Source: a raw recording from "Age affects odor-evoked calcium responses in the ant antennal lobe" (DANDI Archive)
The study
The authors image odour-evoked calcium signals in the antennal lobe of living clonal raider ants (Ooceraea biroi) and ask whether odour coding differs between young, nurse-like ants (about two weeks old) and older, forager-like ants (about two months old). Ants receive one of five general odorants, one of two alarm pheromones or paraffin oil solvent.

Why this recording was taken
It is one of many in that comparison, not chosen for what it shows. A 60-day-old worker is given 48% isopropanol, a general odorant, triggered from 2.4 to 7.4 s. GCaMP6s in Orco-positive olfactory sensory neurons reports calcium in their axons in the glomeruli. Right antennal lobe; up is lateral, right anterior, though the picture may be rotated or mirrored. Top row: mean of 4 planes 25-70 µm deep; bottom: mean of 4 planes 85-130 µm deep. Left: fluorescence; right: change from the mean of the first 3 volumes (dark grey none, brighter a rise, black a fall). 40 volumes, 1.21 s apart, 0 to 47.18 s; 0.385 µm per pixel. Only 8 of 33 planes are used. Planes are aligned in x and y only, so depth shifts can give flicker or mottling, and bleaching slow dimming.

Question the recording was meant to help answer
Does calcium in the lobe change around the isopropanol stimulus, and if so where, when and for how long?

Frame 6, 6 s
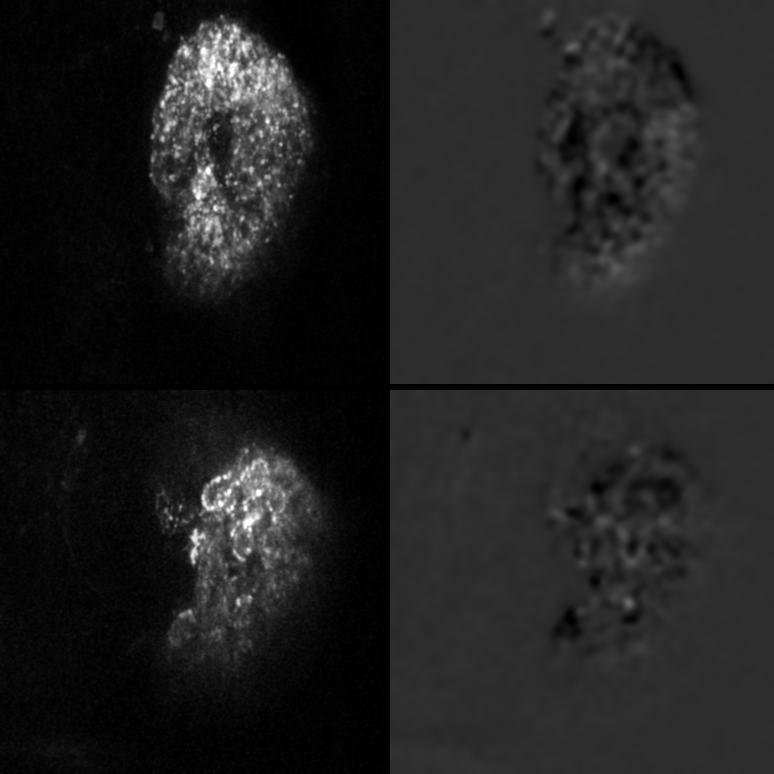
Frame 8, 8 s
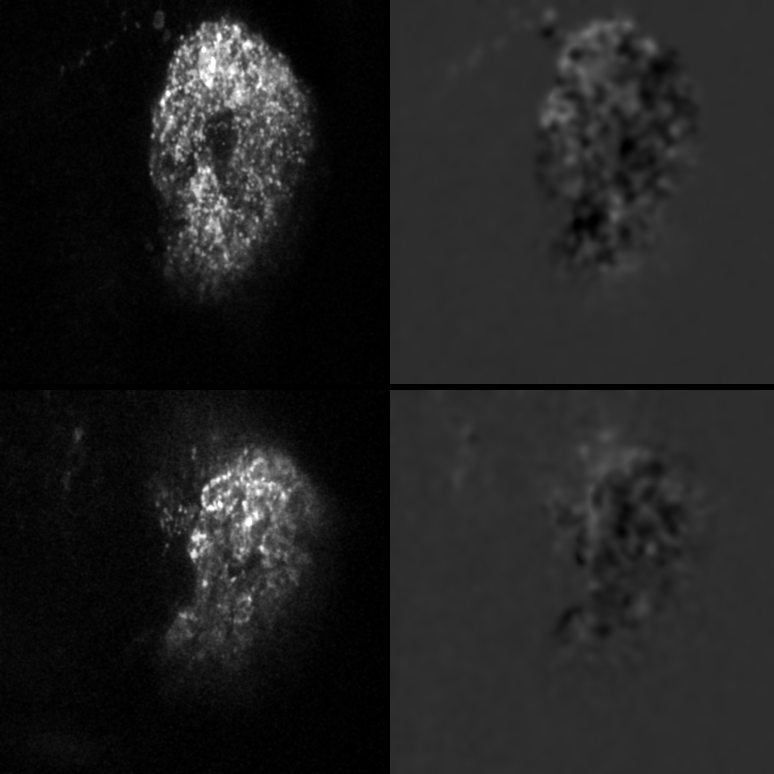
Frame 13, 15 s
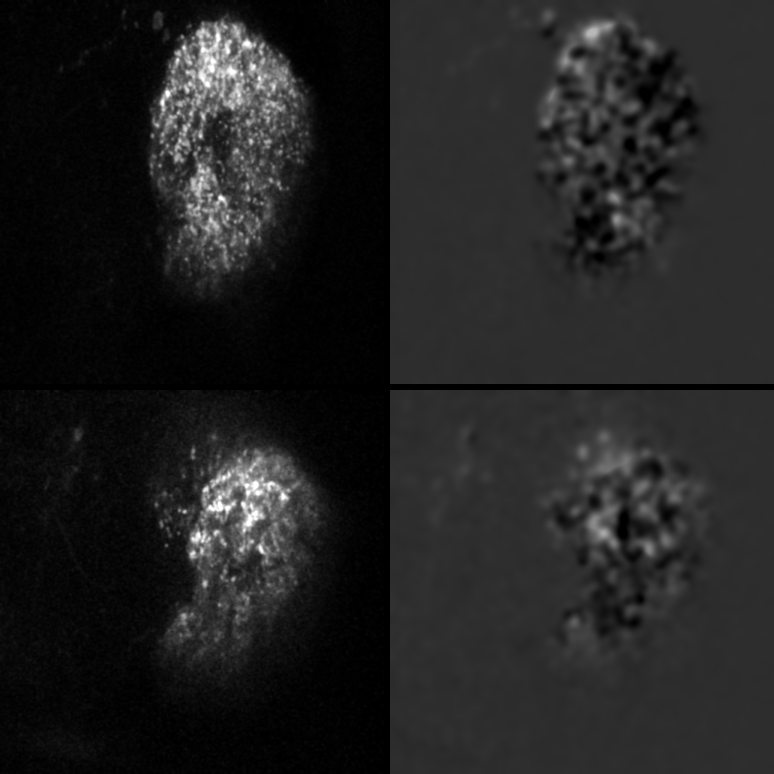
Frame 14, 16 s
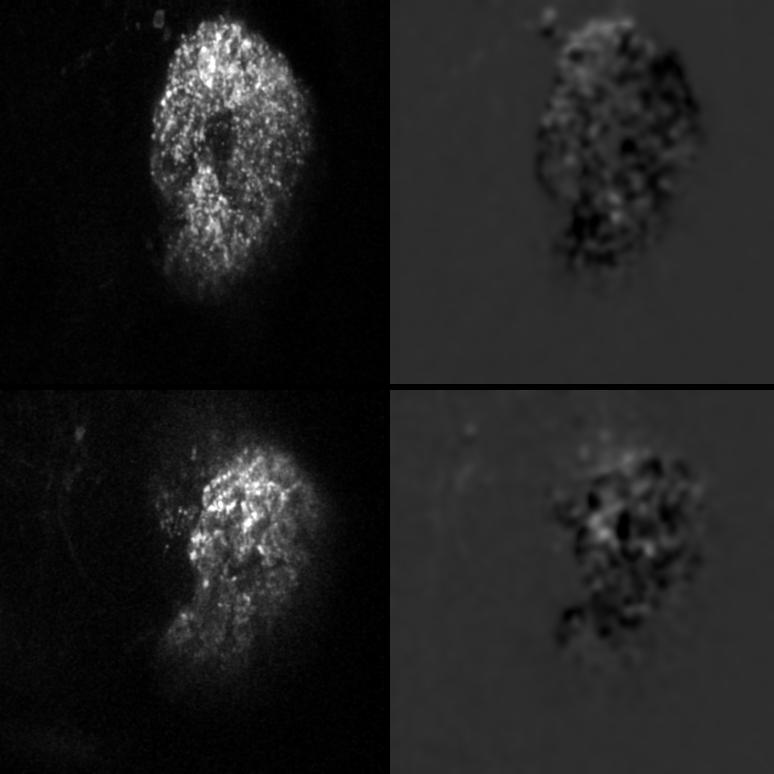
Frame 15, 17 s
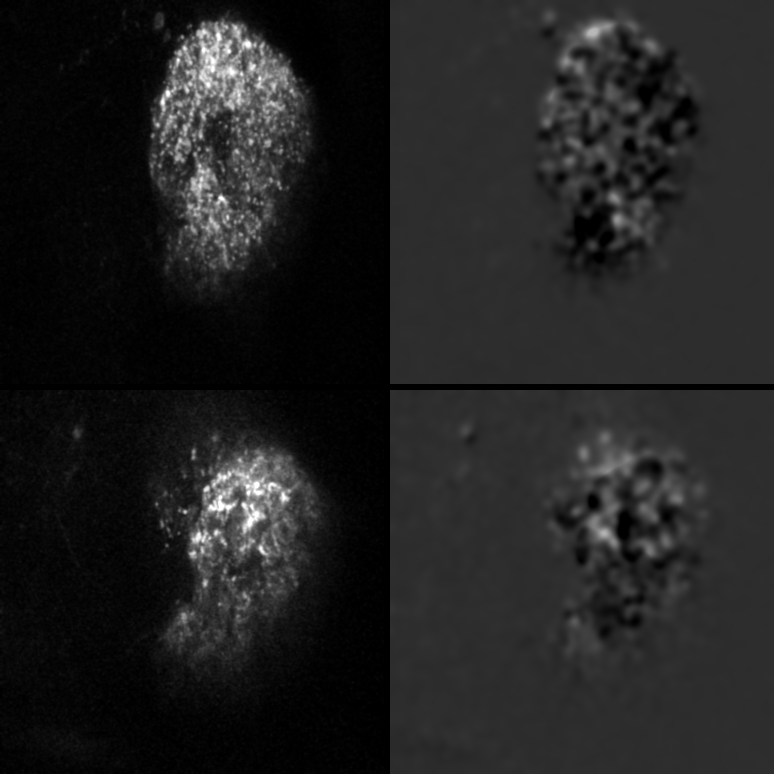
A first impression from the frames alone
Candidate isopropanol response in one glomerulus that survives near-returns of the lobe. Seen (values from the notes): it rises about 8% at 6 s, about 14% at 7 s when the lobe is near its resting level, about 16% at 10 s, and is still about 7% up at 16 s, again near rest. At 34 s, at a similar level, it has dimmed far more than the lobe average. Known: a general odorant should drive a few discrete glomeruli, and GCaMP6s decays over seconds. Inference: lingering sensory calcium explains this better than depth change alone, but the lobe also moved during the stimulus.

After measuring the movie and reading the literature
Isopropanol lights up one patch twice
In one older ant a small oval patch of smell-nerve endings brightened in 2 of 2 isopropanol trials and stayed bright for about eleven seconds afterwards, which is probably an ordinary smell response rather than brain movement, although a smaller rise in 1 alarm-pheromone trial and the lack of a solvent trial mean isopropanol is not proven to be the only cause.

Two things stand against a firm claim. There is no solvent trial here, and the one alarm-pheromone trial of this ant is not a clean negative: its oval rises 4.7% after depth matching, with 6 of 217 other positions as high. So the claim is about one ant and three trials, and isopropanol specificity is inferred.

The rise itself is seen. A by-eye ellipse over the oval is flat to frame 5, rises 4 to 12% over frames 6 to 9, then falls. Relative to the lobe it peaks at 15%. One part of the first note is loose: at 34 s the oval has not dimmed more than the lobe since baseline (10% against 11%), only more than it did since frame 14.

The raw trace cannot settle the cause. The lobe shifts at frame 6, surrounding tissue brightens equally at first, and 4.6% of other patches rise as much. Each image averages four planes aligned only in x and y, so a bright structure sliding into view could mimic a response. I therefore compared each frame with baseline or late frames whose surroundings matched best. With r at least 0.90, the oval is brighter in 9 of 9 frames, by 10.6%, and 0 of 211 other positions do as well; late sham windows give at most 3.1%. It is back to 1% by frame 23.

The second isopropanol trial is stronger. The oval lights up with a clear outline, 28 to 31% above the lobe at frames 6 and 8 and back to 1 to 2% by frames 19 to 20. Strictly matched, 5 of 5 frames are positive, by 16.9%, with 0 of 227 positions as high. But its brightest frames have no good late match, and only two frames within 6 to 16 pass r 0.94 (12.7%, 4 of 227 as high). Matching across trials failed. The pheromone trial also moved less, so it is a weak control for motion.

My reading, at 82%, is a stimulus-evoked calcium rise in sensory axons mixed with movement, mainly isopropanol-driven at about 70%. That the oval is one glomerulus, and what makes the tail last about 11 to 12 s past the trigger, are untested.

The biology is ordinary. The nearest paper is the source: it chose odours that drive the lobe, scores frames 9 to 14, and finds that broad isopropanol responses largely vanish with age. A local residual response does not contradict that and may be in Figure S3A, which I could not see. Slow decay is known in Camponotus projection neurons, and calcium outlasting odour in fly sensory axons. What is left is a lead: 2 of 2 other old ants also show local shallow rises to isopropanol, not matched to this oval.

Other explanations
Depth shift alone: about 8%. For: the lobe moves from frame 6 in the main movie and 5-6 in the repeat; ring rises too in the main movie; the pheromone trial moved less (mean local r to baseline 0.90 against 0.73 and 0.80), so its smaller rise is also what motion would predict. Against: excess at r>=0.94 in both isopropanol trials, decaying while well matched; sham windows at most +3.1%.
Solvent, airflow or any-odour response: about 9%. For: small rise in the pheromone trial; no solvent movie. Against: that rise is two to four times smaller.
Bleaching, normalisation or display artefact: about 1%. Oval/lobe returns to baseline in the repeat; clipping lowers the rise.
Projection, averaging and excerpting: each shallow image averages 4 planes 15 um apart out of 33, aligned only in x and y. That could make a false rise if a bright structure slides into one of the planes, and could merge two glomeruli into one oval. It is the main remaining route to an artefact and is counted under depth shift.
The tail may be lingering odour, GCaMP6s decay or continued firing; not separable here.

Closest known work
PMC11265976 (opened): nearest; same dataset, odour and age. Reports isopropanol responses and their age decline for lobe averages and six alarm glomeruli. Left as new: only a local, repeated rise in one old ant at an oval the text read does not describe.
PMC2841603 (opened): Camponotus antennal lobe, other aliphatic alcohols; slow return over several seconds, sometimes a prolonged tonic part. Differs: projection neurons, species, 1 s stimulus.
PMC5960692 (opened): Drosophila sensory axons show calcium changes outlasting odour, including 1-butanol. Differs: species, odour.
PMC13733831 (opened, abstract only): same species and indicator, spontaneous activity in pupae.
The group's earlier 90-day study was searched for by title and not found; it may plot the same response.

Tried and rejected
Raw null test in the main movie alone: not decisive (4.6% as high). Ring normalisation: in the main movie oval/ring shows no rise (-2 to 0% at frames 7-9); set aside because the ring itself changes with depth and neighbours may respond, but it goes against the reading. Other candidate ROIs (232,100) and (225,95) fit the described trace less well; (225,95) stays up late, so it follows depth. A second patch at (157,115) rises in both isopropanol trials (depth-matched up to +32% and +24%) but swings about 20% in the pheromone trial; not claimed. In the repeat, a patch at (174,190) exceeds the oval over frames 6-10, 0.25 against 0.19; not followed up. Ellipses of 7x14 and 11x22 px give similar results. Cross-trial depth matching failed, r at most 0.66.

